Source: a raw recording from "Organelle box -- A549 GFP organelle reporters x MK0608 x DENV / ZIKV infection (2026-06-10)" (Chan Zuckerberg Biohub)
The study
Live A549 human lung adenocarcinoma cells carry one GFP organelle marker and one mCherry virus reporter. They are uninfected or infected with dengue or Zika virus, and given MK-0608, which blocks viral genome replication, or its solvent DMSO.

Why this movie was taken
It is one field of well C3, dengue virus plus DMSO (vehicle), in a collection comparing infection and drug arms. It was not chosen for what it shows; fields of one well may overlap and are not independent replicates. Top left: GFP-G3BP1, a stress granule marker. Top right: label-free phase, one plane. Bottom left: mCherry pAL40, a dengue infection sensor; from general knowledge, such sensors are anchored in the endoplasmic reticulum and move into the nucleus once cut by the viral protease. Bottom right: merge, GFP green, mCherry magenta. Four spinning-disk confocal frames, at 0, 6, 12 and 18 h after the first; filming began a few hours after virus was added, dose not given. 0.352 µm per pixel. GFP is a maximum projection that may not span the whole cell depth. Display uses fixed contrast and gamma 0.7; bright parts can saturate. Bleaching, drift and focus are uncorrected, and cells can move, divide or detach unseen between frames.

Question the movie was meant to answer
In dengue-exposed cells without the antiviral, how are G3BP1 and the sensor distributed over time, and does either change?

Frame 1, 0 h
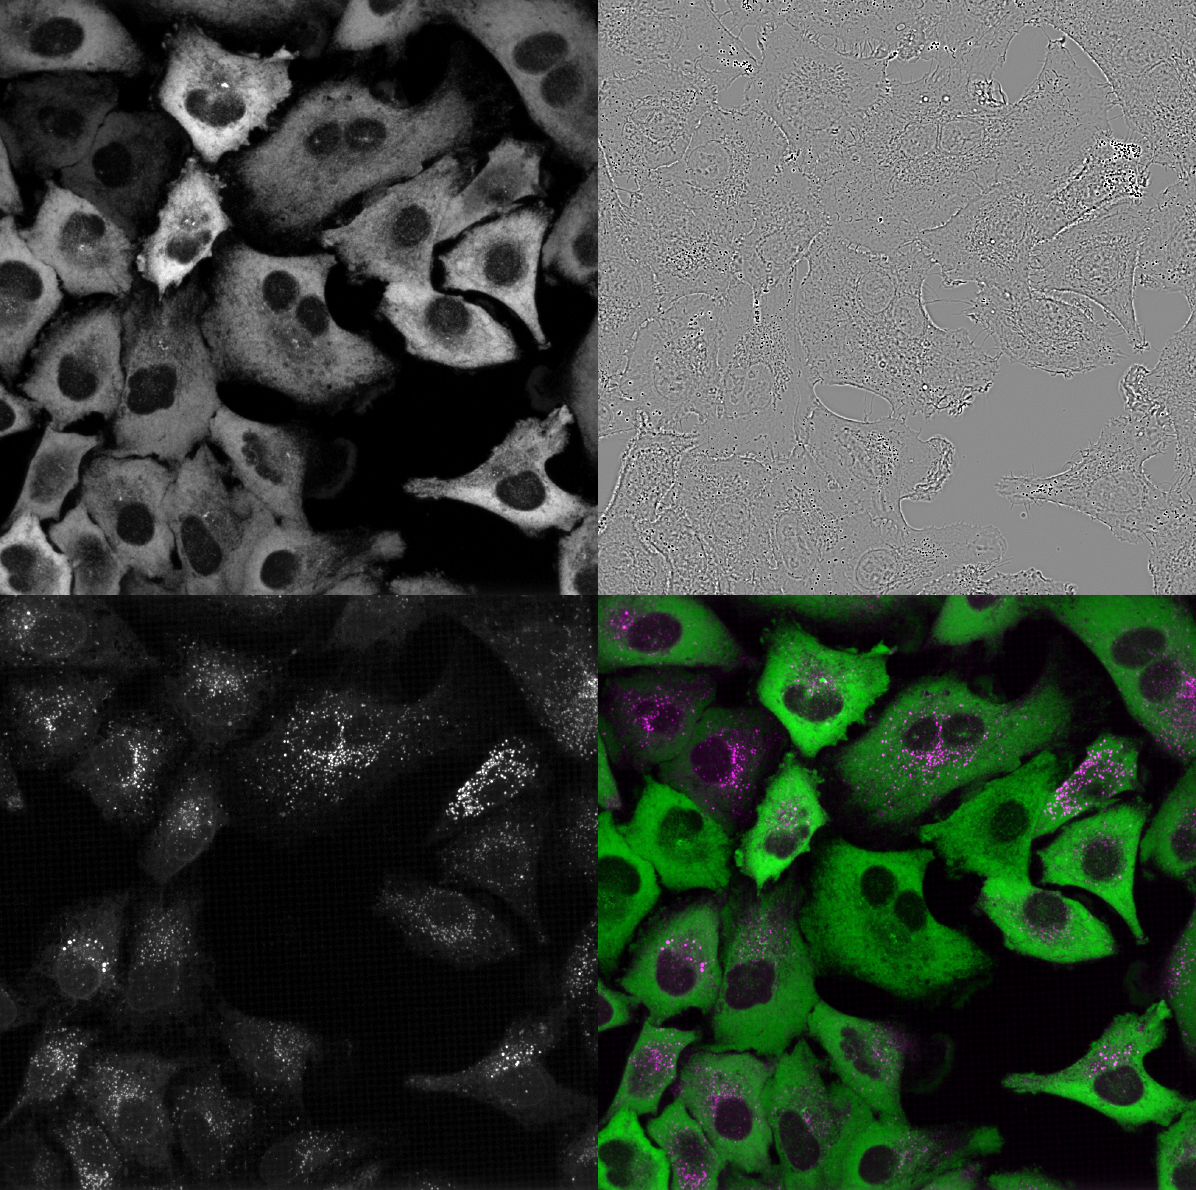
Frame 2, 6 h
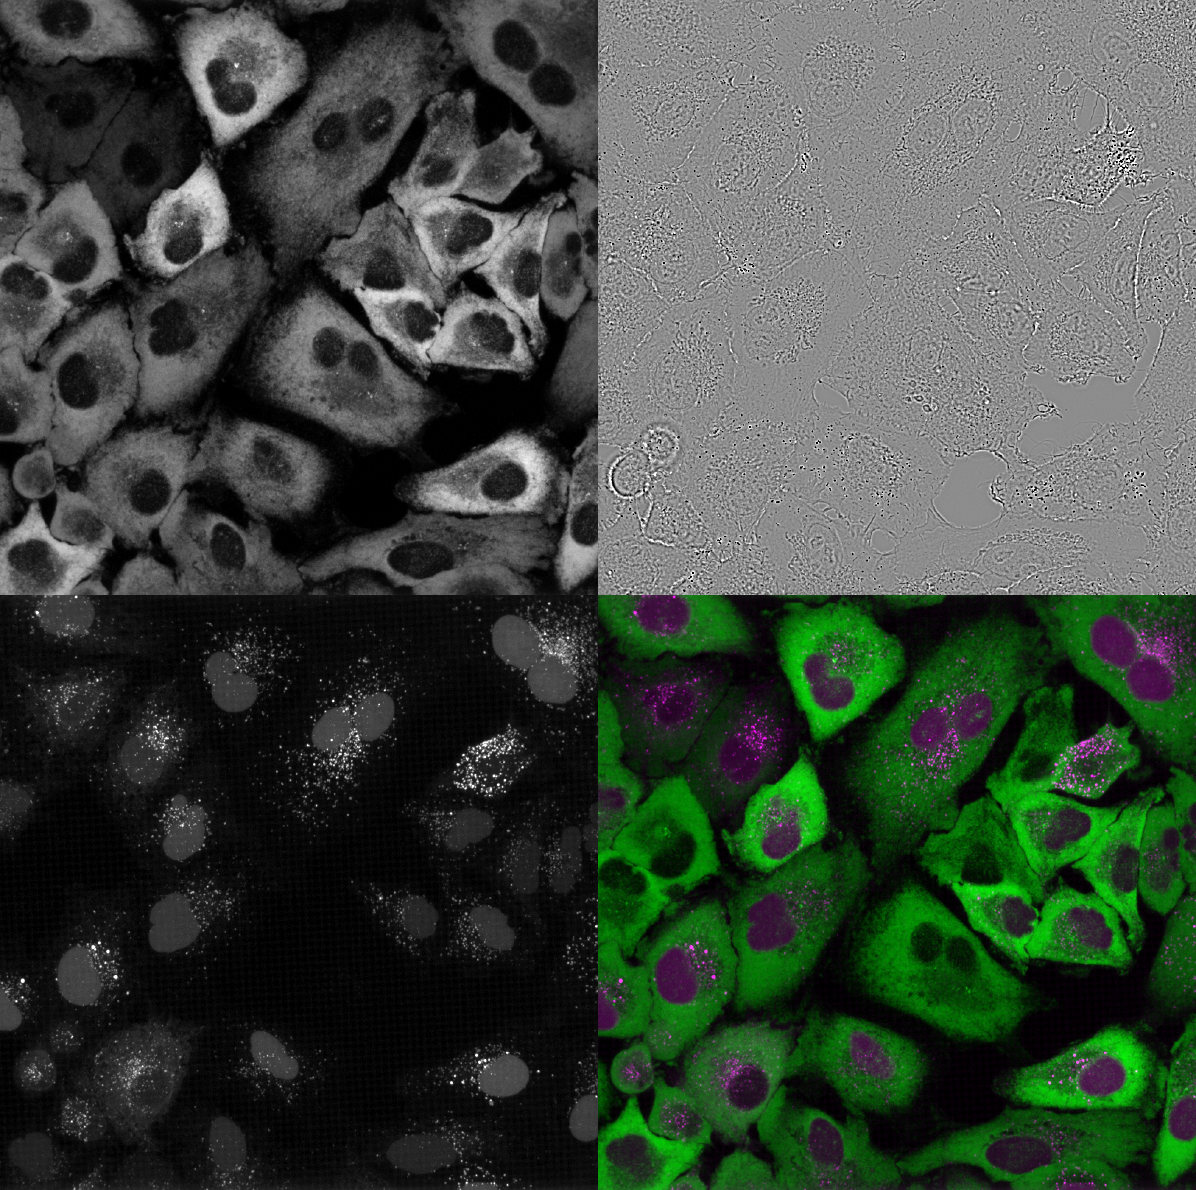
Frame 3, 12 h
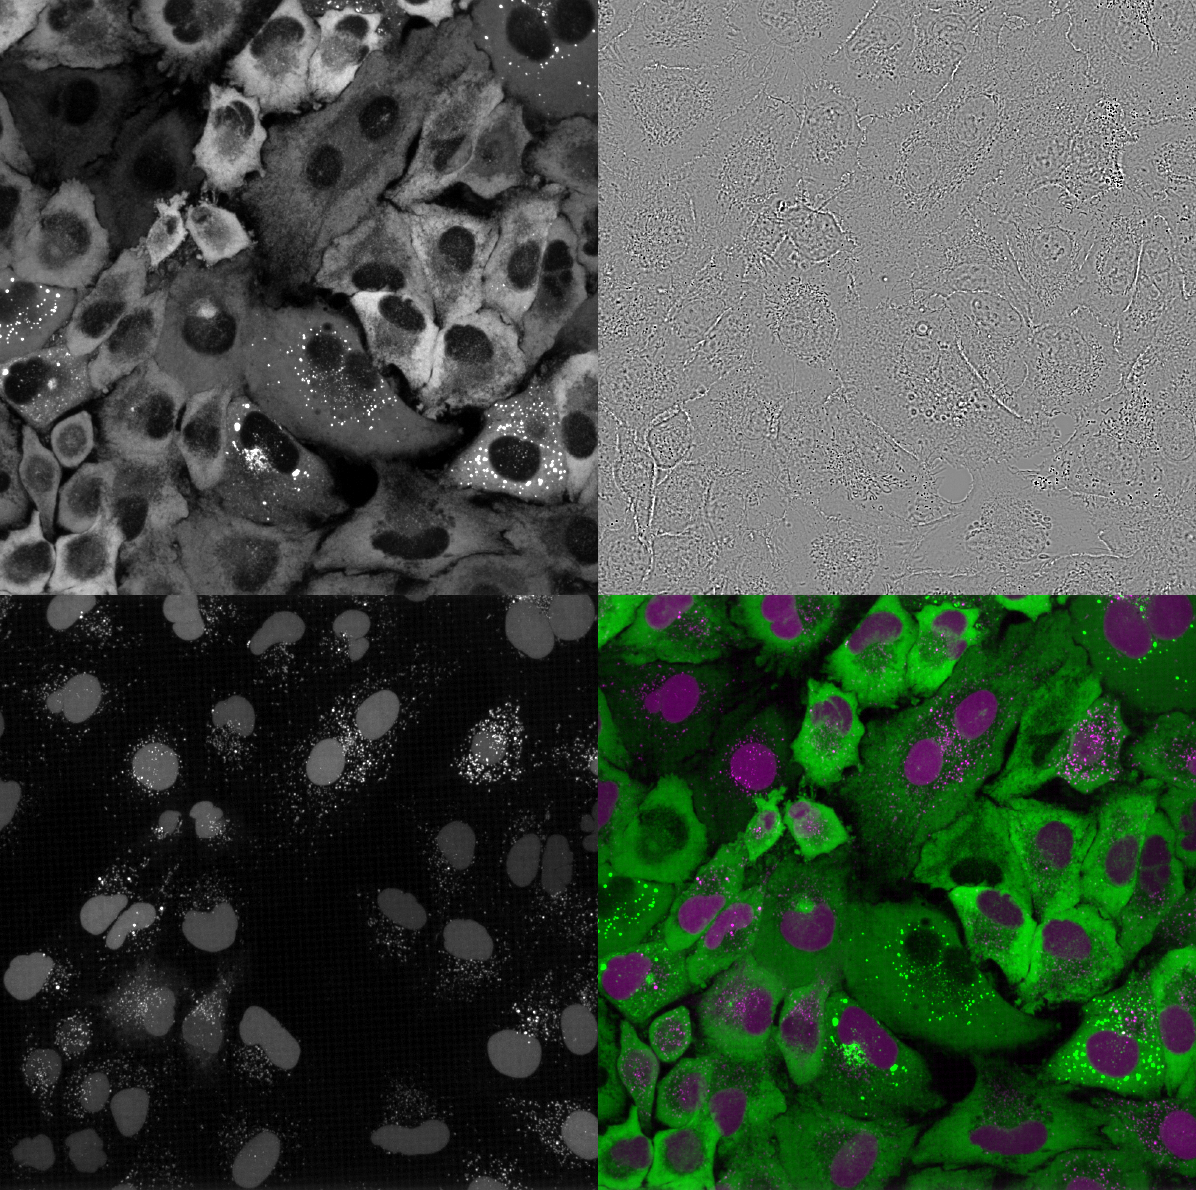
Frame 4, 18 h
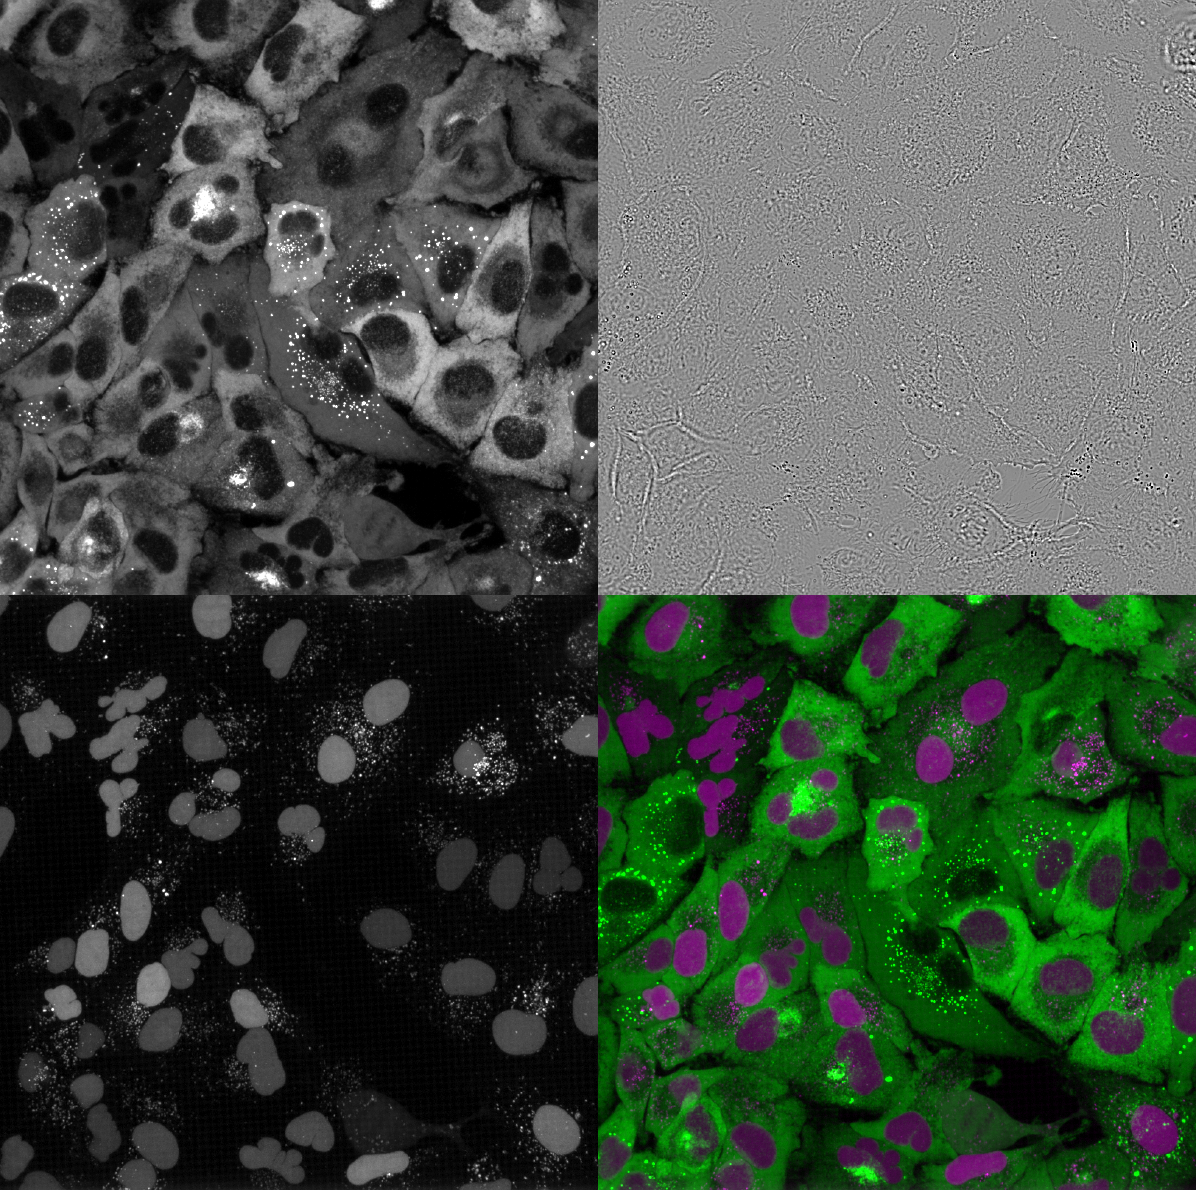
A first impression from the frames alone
Cells with almost no sensor form many small G3BP1 foci, and one keeps them at both late times. Seen: the central binucleate cell is smooth at 0 and 6 h, then has many small foci at 12 and 18 h. Its dark-nucleus neighbour gains foci by 18 h, as does a near-sensorless cell at the left. Most sensor-bearing, nucleus-positive cells remain without scattered foci. Inference: high sensor expression may lower infection, compete for viral protease or alter RNA sensing, or the sensor-negative cells may be a distinct subclone. Established: RNase L activation can yield small round G3BP1 bodies, whereas eIF2α phosphorylation yields stress granules; G3BP1 alone does not separate them. Few cells, no independent replication here, and infection is unconfirmed in these cells.

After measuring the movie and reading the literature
Cells lacking the dengue sensor form G3BP1 foci
In this one field of dengue-exposed cells, four of five cells with no visible infection sensor had many small G3BP1 spots by 18 h, but 14 of 55 sensor-bearing cell segments had them too, and none of five sensorless cells in other fields of the same well reached the same cut-off at 18 h.

Tests the causal claim needs were not possible: no viral antigen, no uncleavable sensor, no RNase L or PKR knockouts; and the 0 h sensor level of sensor-positive cells was not traced.

What is seen. The central binucleate cell has background mCherry in all frames, smooth G3BP1 at 0 and 6 h and many foci later (2, 2, 23, 33). Of four cells sensorless at 0 h, two had foci by 12 h and all four by 18 h; a fifth did not reach the cut-off, so 4/5. Most sensor-positive segments lack foci, but 14/55 have at least six, among them the highest counts. The first reader's picture is right for this field.

What does not repeat. In two other fields of the well, 0 of 5 sensorless cells reached the cut-off at 18 h, against 54/174 sensor-positive segments in three fields (p=0.32). Pooled it is 4/10 versus 68/229 (p=0.49). Nuclear sensor brightness does not track foci at 18 h (|rho| up to 0.15).

What goes against my reading. At 12 h the pool is 3/9 versus 19/190 (hand-worked one-sided p about 0.06); brightness correlations then are inconsistent (0.35 and -0.32 in two fields). One C_3_11 sensorless cell had 13 foci at 12 h, and a few bright foci are visible in another at 18 h. An earlier onset or a modest effect stays open.

Controls. Spots rise in four of four dengue fields, modestly in one MK-0608 field, and not in one uninfected field, whose five sensorless cells at 18 h stay below the cut-off. One field per control is consistent with, not proof of, dependence on viral replication. Sensor absence is pre-existing, since it occurs without virus. That these cells were infected is inference.

Could processing make it? GFP is a maximum projection, so foci of an overlapping cell could be assigned wrongly, and saturation and resizing distort size. But the same processing shows the traced cells smooth at 0 and 6 h, and the foci follow the central cell's body. A sensor outside the imaged depth is unlikely, as neighbouring nuclei are bright. Six-hour gaps hide transient foci.

Known work. RNase L activation gives small G3BP1 bodies in A549 cells (PMC7008361); such bodies are reported in flavivirus infection including dengue (PMC11234502). G3BP1 alone cannot tell them from stress granules. The record reports nothing on this. New would be only a sensor link, which is unproven.

Conclusion: a correct observation of a known kind of virus-associated condensate; its link to sensor absence is best read as small-number clustering. A practical caution follows: sensor-negative cells should not be assumed uninfected.

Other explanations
1. Sensor expression competes for protease or lowers infection or sensing. For: 4/4 traced sensorless cells here; 3/9 vs 19/190 at 12 h. Against: 0/5 in other fields at 18 h, no brightness relation at 18 h. About 8%.
2. Sensor-negative subclone with a different response. For: sensorless cells lie in patches and the four positive cells here are two adjacent pairs. Against: 0/5 elsewhere at 18 h. About 7%.
3. Foci from GFP-G3BP1 level or stress unrelated to virus. For: foci correlate with GFP in some sets (C_3_11 at 18 h rho 0.32, p=0.011; C_3_5 at 12 h 0.35, p=0.015; uninfected at 18 h 0.26, p=0.024). Against: no segment >=6 in the uninfected field at 12 or 18 h, though 3 at 0 h, one of them sensorless, showing the floor. About 3%.
4. Artefact (focus, bleed-through, gap edges, projection). Against: visible by eye, robust to three thresholds. About 2%.
RNase L-dependent bodies vs stress granules: not separable here; small size is weak evidence for the former.

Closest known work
PMC7008361 (opened, passages), nearest for appearance: A549 cells with active RNase L form small round G3BP1 bodies after poly(I:C), RNase L knockouts form stress granules. Same cell line and marker; different trigger, no infection sensor.
PMC11234502 (review, opened, passages), nearest for virus: RNase L-induced bodies seen in several flavivirus infections and containing subgenomic flavivirus RNA in dengue, Zika and West Nile infection; says flaviviruses do not inhibit G3BP1. No comparison by reporter level.
PMC9640912 (opened, passages): ER-anchored, protease-released nuclear dengue reporter, translocation from about 8 h. Same sensor principle; no G3BP1 result in the passages read.
Abstract only: PMC8177694 (RNase L and dengue, cell-to-cell heterogeneity); PMC5225315 (dengue and Zika uncouple translation repression from stress responses); PMC6613768 (Zika disrupts arsenite stress granules).
Left as new: only a possible link between lacking the sensor and foci, which did not repeat at 18 h.

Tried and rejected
GFP-only nucleus finder missed nuclei and called gaps nuclei; replaced by combined GFP and mCherry segmentation plus visual curation of sensorless cells. The first version gave no output. Focus-size difference at 12 h (p 7e-7) not used: foci, not cells, are the units and saturation is common. Within-field p=0.025 not relied on: post hoc, few adjacent cells. MK-0608 sensorless nucleus with 15 assigned foci left ambiguous: foci may belong to a large sensor-positive neighbour. Phase not analysed; field overlap within C3 not checked; only four of eleven C3 fields were available and opened, and one field per control arm.

